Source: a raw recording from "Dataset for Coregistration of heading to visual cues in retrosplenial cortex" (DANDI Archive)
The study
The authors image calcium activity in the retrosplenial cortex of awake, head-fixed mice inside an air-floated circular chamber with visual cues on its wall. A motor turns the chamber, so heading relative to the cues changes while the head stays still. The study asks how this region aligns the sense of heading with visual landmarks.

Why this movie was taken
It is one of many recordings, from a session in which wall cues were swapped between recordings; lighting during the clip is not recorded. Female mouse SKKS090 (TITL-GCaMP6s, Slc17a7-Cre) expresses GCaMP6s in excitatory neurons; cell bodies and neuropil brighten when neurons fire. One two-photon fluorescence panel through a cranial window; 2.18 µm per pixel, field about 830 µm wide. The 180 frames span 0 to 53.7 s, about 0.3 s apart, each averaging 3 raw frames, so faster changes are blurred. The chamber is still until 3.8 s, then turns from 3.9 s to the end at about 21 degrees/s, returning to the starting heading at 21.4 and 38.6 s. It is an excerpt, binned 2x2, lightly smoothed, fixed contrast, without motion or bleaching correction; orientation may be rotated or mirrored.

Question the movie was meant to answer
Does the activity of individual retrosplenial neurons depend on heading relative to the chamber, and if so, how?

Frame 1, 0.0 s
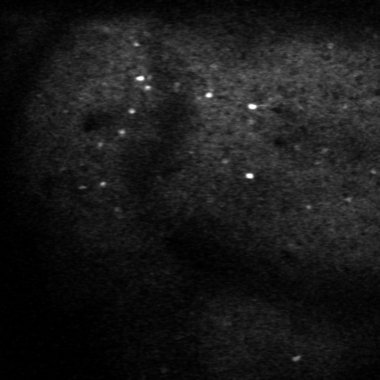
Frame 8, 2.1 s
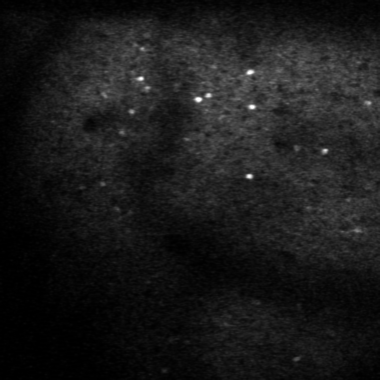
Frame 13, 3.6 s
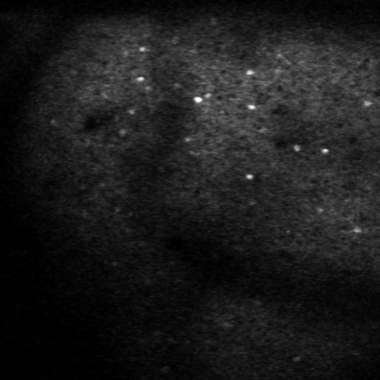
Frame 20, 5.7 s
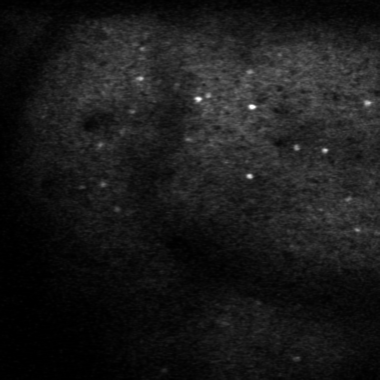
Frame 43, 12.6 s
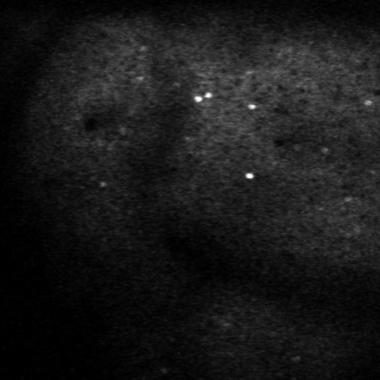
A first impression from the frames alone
The opening activity pattern is nearly recreated after one full turn, and its core is lit again after the second. Seen: the close-ups at 22.5-22.8 s (about 20-30 degrees) look strikingly like 0.0 s (starting heading). The upper pair across the band, a faint companion beside its upper cell, two fainter cells below, a faint soma in the band, the bright pair with only the far member strong, and the farthest row soma with its process are all present. The pattern is very different at 12.0-12.6 s, when the cells across the band are nearly dark and both pair members glow. At 38.1-39.6 s the same core is lit again, with extra cells added. Inference: a specific ensemble may be reactivated near the starting heading. Against this, the pattern had already broken up by 2-3.6 s while the chamber was still, and many core cells stay lit between 24 and 38 s, so much of the contrast comes from the first turn. A recurring internal state or a return of the same focal plane could look the same. This tempers the summary's statement that patterns did not become more alike after a turn; that may hold for the whole field but not for this subset.

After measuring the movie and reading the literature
A cell pattern returns once; heading link unproven
In one recording, the set of brain cells glowing at the start lit up together again about 22 seconds later, near the original heading, but it did so clearly only once, and three turns of a slowly changing field of cells are too few to say whether heading or a drifting internal state brought it back.

The decisive test of a heading-linked ensemble needs many turns with running and pupil records; this excerpt has two returns to its starting heading. Within that limit, the pattern return is real but its cause is open.

Retrosplenial cells here stay bright for many seconds, so the field moves slowly between sets of lit cells. The eight named cells are all on at 0-1.5 s, mostly dim at 5-12 s, and all on again at 22.5-24 s, with the near member of the bright pair dim both times. The match extends to cells nobody picked: r 0.52 with the core removed. It is carried by few cells, 6 of 9 strongly lit opening cells. Clipping does not make it, since it holds without the most clipped cells, and texture outside the cells gives no sign of a special focal plane.

Against a heading signal: with the chamber still, the field's match to its own opening fell to 0.06-0.16 by 2.1-3.6 s. The wider field returned at 1 of 2 returns, and in 0 of 5 other movies. The core is fully on at 33 and 36 s, away from the starting heading. Turn-to-turn tuning shows no excess in 60 cells (6 in the top two ranks, 5 expected), and there is no bump at one turn.

For a heading signal: in all three turns more core cells are on near the starting heading than elsewhere (overall p 0.006, 0.03 after 8.1 s). The core was chosen partly because it is lit there, and random sets of bright cells do as well 17% of the time, so this cannot settle it. At fixed times the first return is unusual for 60 cells (p about 0.01), weaker for 115 (0.07) and core plus near member (0.12); with time not chosen, p is 0.07-0.56. Both-return tests give 0.0025-0.042. The core also only partly fades at rest: 5.8 of 8 stay above 60%. The tuning test would have missed modest tuning.

I favour slow correlated activity returning once near its opening state, about 60%, with a mixed heading contribution about 25%. The driver is untested: image motion explains little, although retrosplenial neurons are known to follow locomotion. The source paper reports heading tuning averaged over many turns, and recurring spontaneous ensembles are known in visual cortex. What remains as new is a single recurrence in one clip.

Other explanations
1. A real heading component mixed with slow state (about 25%, raised after the near-far count). For: first return within 0-43 deg of starting heading; near-far excess of core cells in 3 of 3 turns; about 14% heading cells in the paper, so some are expected. Against: state changes at fixed heading, no whole-field return at turn 2, no tuning excess in 60 cells, 0/5 movies, biased choice of core.
2. A measured behavioural state such as quiet standing (about 10%; could also drive the slow activity). For: little image motion at 0-0.9 s (0.10 px/frame) and 37.5-39.9 s (0.16), more at 9.3-21 s (0.69). Against: equally quiet 1.2-9 s (0.08-0.15) shows a different pattern; the return at 21.3-23.7 s is only intermediate (0.30); correlation with start-similarity only -0.13. Image motion is a poor proxy for running or arousal.
3. Return of the same focal plane (about 3%). For: residual texture match rises very slightly at 21-24 s (0.02-0.04) and 38 s (0.03). Against: raw texture match is no different from other times; neighbouring pair members go opposite ways.
4. Display, averaging or excerpting (about 2% as sole cause). Averaging 3 raw frames, 2x2 binning and light smoothing could not create a match 22 s apart, though blurring prolongs each state. Clipping flattens some core cells but dropping them leaves 0.52. The excerpt matters most for interpretation: it starts in the tail of something unseen, and supplies only two returns. Single-plane imaging leaves small depth shifts possible.

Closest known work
Nearest opened: PMC10082791, the source of these data; same cells' heading tuning over many turns. Left as new: only that one opening ensemble recurred once at about one turn in one clip, without proven heading dependence.
PMC8376248 (passages opened): awake mouse visual cortex ensembles recur spontaneously and across days, above shuffles. Same: co-active groups recur without a dedicated stimulus. Differs: area, many recurrences.
PMC10932540 (passages opened): RSC and thalamic head-direction representations drift together, particularly in darkness. Same: RSC direction signals can shift relative to the world. Differs: tetrodes, freely moving, decoded heading rather than recurring ensembles.
PMC7438634 (passages opened): RSC neurons strongly modulated by locomotion. Same area and method; makes a behavioural driver plausible. Differs: no recurrence.
PMC6013279 (search abstract only): RSC memory ensembles re-activated at retrieval; different task.

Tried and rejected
- My first submission called the heading reading 'not supported' and left out the both-return and return-minus-still p values; the near-far count, which favours heading, had not been run. Verdict changed to 'cannot tell'.
- Independent circular shifts of cells destroy cell-cell covariance and wrap-around corrupts the maximum statistic; replaced by common-phase surrogates.
- The both-return statistic is not very specific: rec_16005547 (111 cells) reaches p 0.04 with r only 0.01.
- Smoothed texture test shared noise between frames; redone in separate 1.2 s windows.
- Undetrended turn 1 vs 2 tuning agreement (0.093) fell to 0.018 after removing slow trends.
- Without z-scoring, core similarity is 0.91 at first return and 0.94 at 38-40 s, but also 0.97 at 33 s; over 115 cells, 0.92 at first return, 0.82 at second, 0.69 at 2.1-3.6 s, so bright cells dominate that measure.
- Core plus near member is no better at turn 1 than random sets of 9 of the 40 brightest (77% do as well), but in the top 2% at turn 2.
- Tissue match to rec_16005552 failed (r 0.00). First registration script failed.

